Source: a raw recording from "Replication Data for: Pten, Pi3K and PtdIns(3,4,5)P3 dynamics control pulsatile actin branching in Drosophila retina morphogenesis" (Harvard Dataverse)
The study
The authors film living Drosophila retinas (pupal stage inferred, exact age not recorded) by confocal microscopy, mostly one projected stack a minute for about an hour. They compare wild-type eyes with pten3, Pi3K21B and Rac1 Rac2 mutant eyes, Rac1 overexpression and Pi3K-CAAX clones, using reporters of junctions, F-actin, myosin II, Abi, PIP3, Rac1, Pi3K and Pten.

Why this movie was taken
It is one of several recordings of eyes overexpressing Rac1 (GMR-GAL4, UAS-Rac1, UAS-dicer), for comparison with other genotypes. The file name suggests a shift from 18 to 25 C, timing unknown. Ommatidia are seen face-on. Green is Utrophin::GFP (F-actin), magenta is Sqh::mCherry (myosin II), and overlap is white. In general, each ommatidium has four cone cells inside two primary pigment cells, surrounded by lattice cells and bristles; nothing is labelled here. Only 3 frames, about 60 s apart (0 to 2 min); 0.133 µm per pixel before downscaling. The file name says z-stack, but the timestamps indicate a short time series. No stimulus is recorded. Frames were z-aligned, smoothed and projected, so depth is lost; focus drift and bleaching can alter brightness and visible area.

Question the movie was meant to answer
How are F-actin and myosin II distributed in the cells of a Rac1-overexpressing retina, and do they change between frames?

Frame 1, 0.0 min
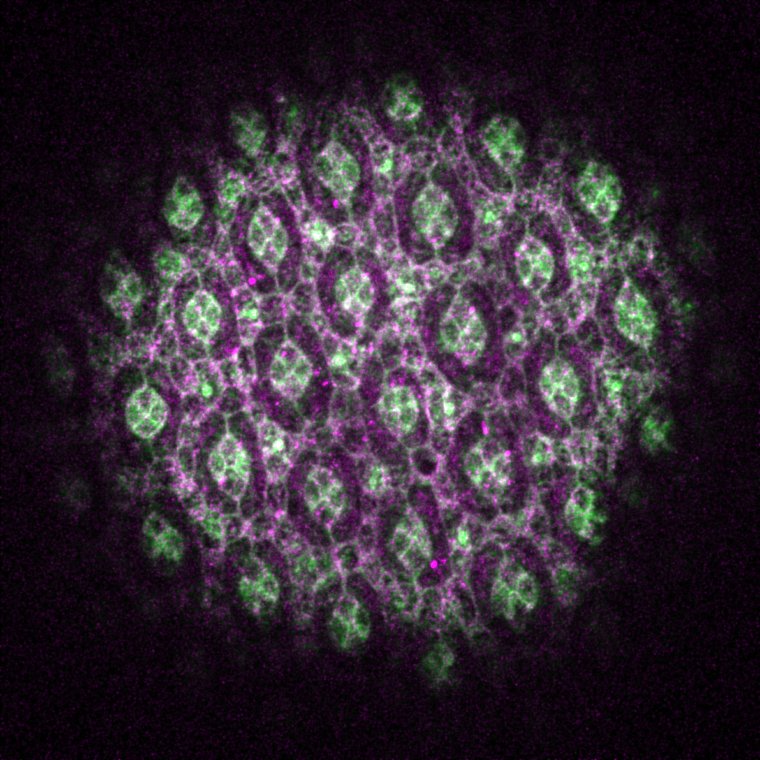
This is the developing fly eye, an epithelium of repeating ommatidia in which four cone cells sit inside two primary pigment cells, and lattice cells and bristle groups fill the space between units. These cells shape one another through their apical junctions. Rac1 normally promotes branched actin assembly through the SCAR/WAVE complex and Arp2/3, which pushes contacts outward, while myosin II pulls on actin to shorten them. Here GMR-GAL4 drives extra Rac1 in the retina, probing how this balance shifts, although in other hands this driver was inconsistent in cone cells [PMC12848579].

The ommatidial plan survives: most central units keep a cone cluster enclosed by primary cells, with thin primary–primary contacts running from the cluster's poles. Utrophin::GFP is strongest in the cone cells, as a mesh across their apical surfaces as well as along their borders. In many clusters the inner cone–cone contacts meet near the middle and separate the four cells, while in others the mesh hides them. The primary cells hold little F-actin, with diffuse, speckled Sqh::mCherry. The lattice looks disordered, with small, irregular cells often more than one deep and both markers overlapping along their contacts. Compact F-actin-rich spots there are probably bristle cells, since similar spots sit at regular lattice corners in wild-type eyes.

The cone mesh need not reflect excess Rac1, because wild-type retinas from the same study also have F-actin-rich cone cells inside F-actin-poor primaries. The crowded, irregular lattice is the better candidate for a Rac1 effect, but age is not matched, and extra lattice cells could equally reflect a young retina.

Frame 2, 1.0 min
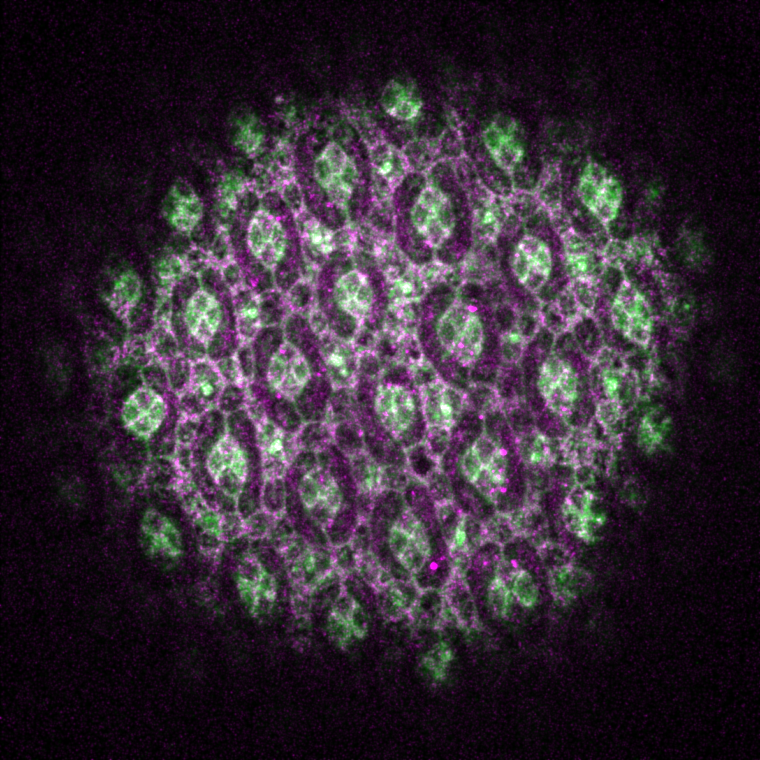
Over this minute the cells keep their neighbours while the actomyosin inside them partly rearranges. Each central cone cluster stays enclosed by the same two primary cells, the polar primary–primary contacts persist, and I can see no clear neighbour exchange or cell loss in the lattice. The Utrophin::GFP mesh in the cone cells keeps its overall density, and much of its pattern can still be recognised, with finer strands changed in places. Individual filaments in other cells turn over in seconds to tens of seconds, so strands that last a minute are probably bundles or networks renewed in place.

The clearest local change is in one central cone cluster, where a straight F-actin line now crosses most of the cluster, probably along cone–cone contacts. A minute ago only its upper half stood out. Sqh::mCherry shows no matching line, so actin may have built up there without much myosin II. A true exchange of cone-cell neighbours takes about 10 h in normal eyes [PMC8180261], so this is more likely a change in actin along existing contacts.

Sqh::mCherry puncta also vary. A bright one in a primary cell has dimmed and another at a cone-cluster margin has brightened, but about two-thirds of the brightest spots are still there. They could be myosin clusters or mCherry-rich vesicles. In the lattice, one small cell's F-actin-poor interior has grown by about 15%. Apical relaxation could do this, but so could a small local change in depth.

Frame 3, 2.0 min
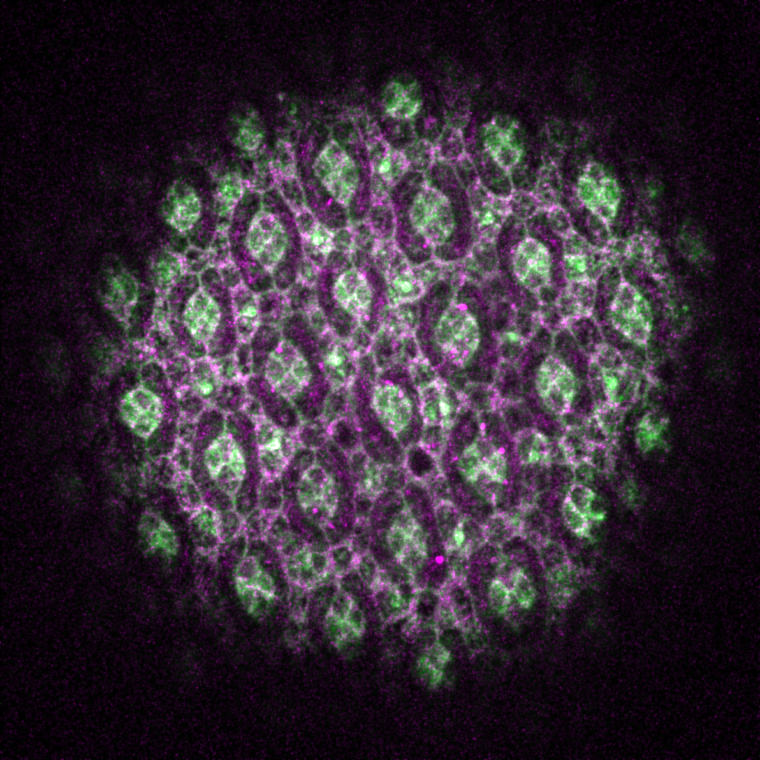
The retina's architecture holds while the actomyosin keeps shifting inside it. Cone clusters stay enclosed by the same primary pairs, and I see no clear neighbour exchange. In the cone cells the Utrophin::GFP mesh has again changed only in part and without a consistent gain or loss, as expected if filaments assemble and disassemble at similar rates. The straight F-actin line that crossed one central cone cluster has weakened, and shorter contacts now meet there at a bright central node, so that build-up was brief. Two intervals cannot establish a repeating pulse or a trend.

Several bright Sqh::mCherry puncta outlast a minute. The one in the lower ommatidium's primary cell has moved away from its earlier place by about a tenth of the distance between ommatidia, while its cone cluster barely moved. Another remains at a cone-cluster margin, slightly displaced, while several around neighbouring clusters have dimmed. Persistent, mobile spots are probably vesicles or aggregates, whereas the short-lived ones could be myosin clusters or have left focus.

The small lattice-region cell with an F-actin-poor interior has grown by about another 15% and is now nearly round, which suggests apical expansion. A second small cell nearby has also lost signal from its interior in both reporters. Some peripheral ommatidia brighten slightly, so the imaged depth on this domed eye has probably shifted a little. But the total F-actin-poor area across the central field hardly changes, so the two cells are changing locally. Loss of medial actomyosin would fit, although local depth remains possible.

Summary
The fly retina is an epithelium in which each cell's apical shape reflects a balance between actin assembly, which can push contacts outward, and myosin II, which shortens them. In this Rac1-overexpressing eye the repeating plan is still present at 0.0 min. Cone clusters rich in Utrophin::GFP sit inside primary cells that are poor in F-actin, and a crowded lattice carries both reporters along its contacts.

From 0.0 to 1.0 min, and again from 1.0 to 2.0 min, the mesh inside the cone cells changes only in part: much of its pattern is still recognisable and its overall density stays similar. At 1.0 min a straight F-actin line crosses one central cone cluster, and by 2.0 min it has weakened to shorter contacts around a bright node. Sqh::mCherry puncta dim, brighten or shift, and several last through all three frames. One small lattice-region cell's F-actin-poor interior grows by about a third. Cone–primary enclosure and the polar primary–primary contacts persist, and I see no clear neighbour exchange. The actomyosin is therefore remodelling locally inside a stable cell arrangement, though small focus changes probably contribute.

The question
The movie answers this partly. All three frames show the distribution: F-actin is highest in the cone cells, as a mesh and along borders, and in compact lattice spots that are probably bristle cells. It is low inside primary cells, where myosin II is diffuse and speckled. The two overlap along lattice contacts and at some cone-cell borders.

Fine patterns drift across both intervals, in the lattice about as fast as in the cone cells, but without a consistent gain or loss of either reporter. Three frames a minute apart cannot establish pulses, rates or trends. Wild-type eyes from the same study show the same cone-rich, primary-poor F-actin, so that contrast is not a Rac1 effect. Their lattice is generally more regular, with evenly placed bristle spots, so lattice disorder may be one, but age is unmatched and those recordings carry no myosin marker. Projection hides whether the overlapping signals share one depth.

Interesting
Cone and primary cells differ sharply in F-actin, as they do in wild type, so this appears to be a normal cell-type difference that extra Rac1 has not erased. Another study found that GMR-GAL4 did not consistently drive a reporter in cone cells [PMC12848579], so the two cell types may also have received different Rac1 doses. Age-matched wild type, with Rac1-activity and Abi reporters, would test this.

The straight F-actin line in one cone cluster is brief and has no matching Sqh::mCherry line. It may be a short burst of actin assembly along cone–cone contacts, with moderate confidence. Exchange of cone-cell neighbours is unlikely, because it takes about 10 h in normal eyes [PMC8180261]. Imaging every few seconds with a junction marker and Abi would separate actin assembly from junction movement.

One lattice-region cell near the middle of the field has an interior poor in both reporters in every frame, larger at each step and nearly round by 2.0 min. It could be in the relaxed phase of a medial actomyosin pulse, which lattice cells are known to have from about 26 h of pupal life [PMC12848579]. In another recording of this genotype a lattice cell's interior darkened and refilled within a few minutes. It could also be leaving the epithelium, or be a bristle-group cell cut at another depth. I have low confidence in any of these. Unprojected stacks over an hour, with junction, bristle and caspase markers, would separate them.

The Sqh::mCherry spot in the lower ommatidium persists and moves by 2.0 min. A vesicle or mCherry aggregate seems likelier than a contractile cluster, with moderate confidence. Cone cells do have pulsatile medial myosin II meshworks in normal eyes [PMC8180261], so some shorter-lived spots there may be contractile. Imaging every few seconds with Sqh::GFP and a lysosome marker, plus Rho-kinase inhibition, would test this.

